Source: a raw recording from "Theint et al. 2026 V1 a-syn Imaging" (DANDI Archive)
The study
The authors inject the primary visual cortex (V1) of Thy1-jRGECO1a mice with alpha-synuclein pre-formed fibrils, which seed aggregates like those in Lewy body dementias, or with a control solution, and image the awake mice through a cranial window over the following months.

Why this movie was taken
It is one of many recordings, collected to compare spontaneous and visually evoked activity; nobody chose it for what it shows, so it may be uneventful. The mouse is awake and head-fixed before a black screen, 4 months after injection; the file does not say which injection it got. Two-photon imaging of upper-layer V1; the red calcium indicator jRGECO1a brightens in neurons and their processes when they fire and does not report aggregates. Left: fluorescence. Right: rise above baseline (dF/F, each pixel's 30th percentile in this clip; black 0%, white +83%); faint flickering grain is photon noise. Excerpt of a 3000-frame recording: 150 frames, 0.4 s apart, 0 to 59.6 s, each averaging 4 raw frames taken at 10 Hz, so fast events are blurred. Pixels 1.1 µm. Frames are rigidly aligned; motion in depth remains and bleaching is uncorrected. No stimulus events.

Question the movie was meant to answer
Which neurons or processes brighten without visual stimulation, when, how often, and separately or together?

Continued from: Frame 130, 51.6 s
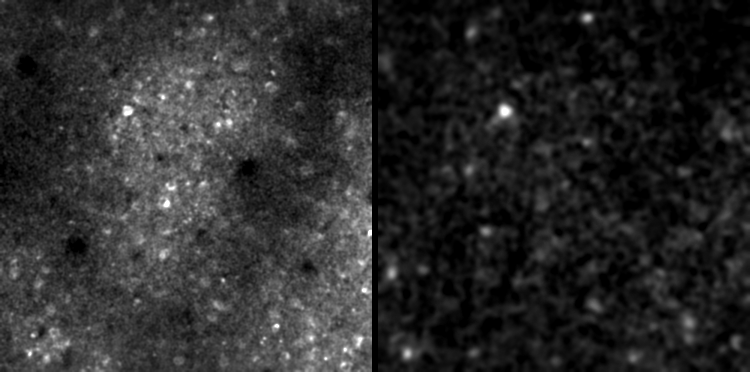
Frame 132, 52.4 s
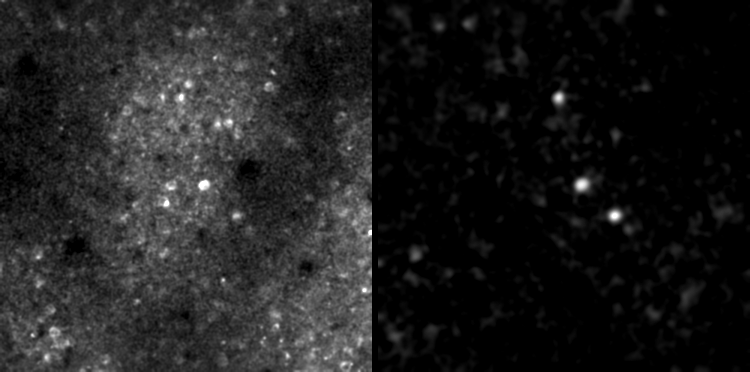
The network hands its activity to three other pyramidal neurons while the neuropil goes quiet, so this is at most a small co-active group rather than a population event. One soma high in the patch, the compact soma beside the central vessel and a soma just below that vessel are raised at 52.0 s, and all strengthen in place by 52.4 s. Since jRGECO1a rises within tens of milliseconds, this build-up suggests continued spiking, perhaps from input shared by these cells; three cells rising together could also be coincidence, as the number active is no more than independent firing would often give. One of the two steadily bright somata near the compact one rises only at 52.0 s.

The neuron at the patch's upper-left margin loses its brilliant signal within 0.4 s, leaving a dim ring in place. With a half-decay of 110 to 180 ms in this type of mouse (PMC6181368), that is the expected decay once spiking stops, so the cell probably fell silent between the two frames.

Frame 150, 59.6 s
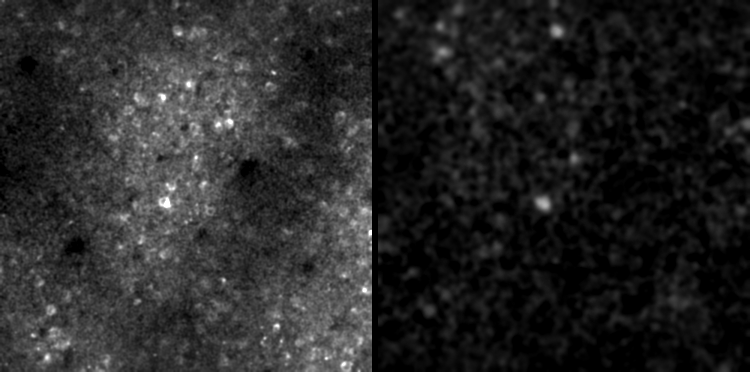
The network keeps to brief turns by individual neurons, with a small co-active group first. By 53.6 s the earlier trio is down to the soma below the central vessel. The soma at the patch's lower-left margin is now brilliant, alongside a distant lower-left soma and the right cell of the steadily bright pair. All three are lower at 54.0 to 54.4 s and strong again at 54.8 s. Two shared peaks in cells more than 100 µm apart suggest common input to this group, although two peaks could coincide by chance. A soma left of the central vessel also rises at 54.8 s, with a thin, faint line beyond it that could be a dendrite.

By 56.0 s the first two are gone and the paired cell is weaker. At 57.6 s an isolated soma near the top edge, toward the right, fires strongly in a single frame. The margin soma fires again at 58.0 s, almost as strongly as before, and is fading at 58.4 s, which makes it one of the most repeatedly active cells here.

At 59.6 s one of the steadily bright somata low in the patch rises, its ring filling in, with modest upper neuropil; the plane is unchanged, so this is probably firing. This stretch is again mostly sparse and individual, with none of the field-wide neuropil rise seen at 50.8 s.

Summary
Pyramidal neurons in awake V1 fire on internal drive from recurrent, thalamic and arousal-related input. Each burst admits calcium, which brightens jRGECO1a; in Thy1-jRGECO1a mice the signal halves in 110 to 180 ms (PMC6181368), so a loss within one frame simply marks the end of spiking. Most of the time activity was sparse: of 147 sites active at some point, two to five stood out locally in a typical frame, and about 88% of events lasted 0.8 s or less.

Strong single-cell bursts included a bottom soma at 3.6 to 4.4 s and an upper-right one at 4.4 to 4.8 s, a top-edge soma at 13.6 s, and a soma at the patch's lower-left margin at 24.8, 27.6, 29.6, 47.2, 53.6, 54.8 and 58.0 s.

This was broken by short joint activations of somata and neuropil at 0.8 to 1.6, 2.8, 5.6, 11.6 to 12.0, 16.0 and 50.8 to 51.2 s. The field-average signal reached 9 to 16% in five of them, and 12 to 25 sites were active at their peaks. Near-silence came before the last, and at 34.4 to 34.8 s.

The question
The movie answers this fairly well. Scattered excitatory somata brighten without stimulation, typically two or three times in the minute. Most do so singly, but not independently: shuffling each site's timing rarely gave more than 13 active in any frame, whereas 14 to 25 were active in the joint events. About half of the sites took part in none of the five main events, and six took part in at least four, where chance predicts almost none. Between events, co-activity was only modestly above chance. Processes brighten occasionally, for example beside the upper-left-margin neuron and at 30.4 s.

Depth motion is not the main cause. Resting somata, dark gaps and vessels kept their contrast through the main events, and local changes were almost all gains. Slight blur or defocus is likely around 1.6 to 3.6 s, and shifts of a micrometre or two cannot be excluded. Exact rates are uncertain because 0.4 s averaging merges fast events and uncorrected bleaching inflates early signals. With injection unknown, nothing here speaks to alpha-synuclein.

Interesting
1. A recurring subset joins the broad events. The neuron at the patch's upper-left margin fired in all five main ones and almost never outside them, whereas the lower-left-margin neuron fired its strongest bursts between them. Shared versus private drive, or recurrent ensembles such as those described in V1 (PMC8376248), could explain this. Confidence is moderate for the recurrence and low for the mechanism. The full recording, with running and pupil size and a calcium-insensitive reference channel, would test it. Excess co-activity also appeared in another spontaneous recording from this mouse and in two other mice, whose injections are also unknown.

2. The short process beside the upper-left-margin neuron brightened with its soma and faded sooner at 51.2 to 51.6 s, and fainter ones did so at 16.0 to 16.4 s, but at 11.6 to 12.0 s it stayed bright. Back-propagating spikes with faster dendritic clearance could explain the first two, and continued firing the third. Confidence is low. Fast imaging of one traced neuron would help.

3. Three cells more than 100 µm apart, at the lower-left margin, at lower left and in the bright pair, peaked together at 53.6 and again at 54.8 s with little neuropil rise. This could be a small ensemble without a population event, or chance. Confidence is low; looking for repeats in the full recording would decide.

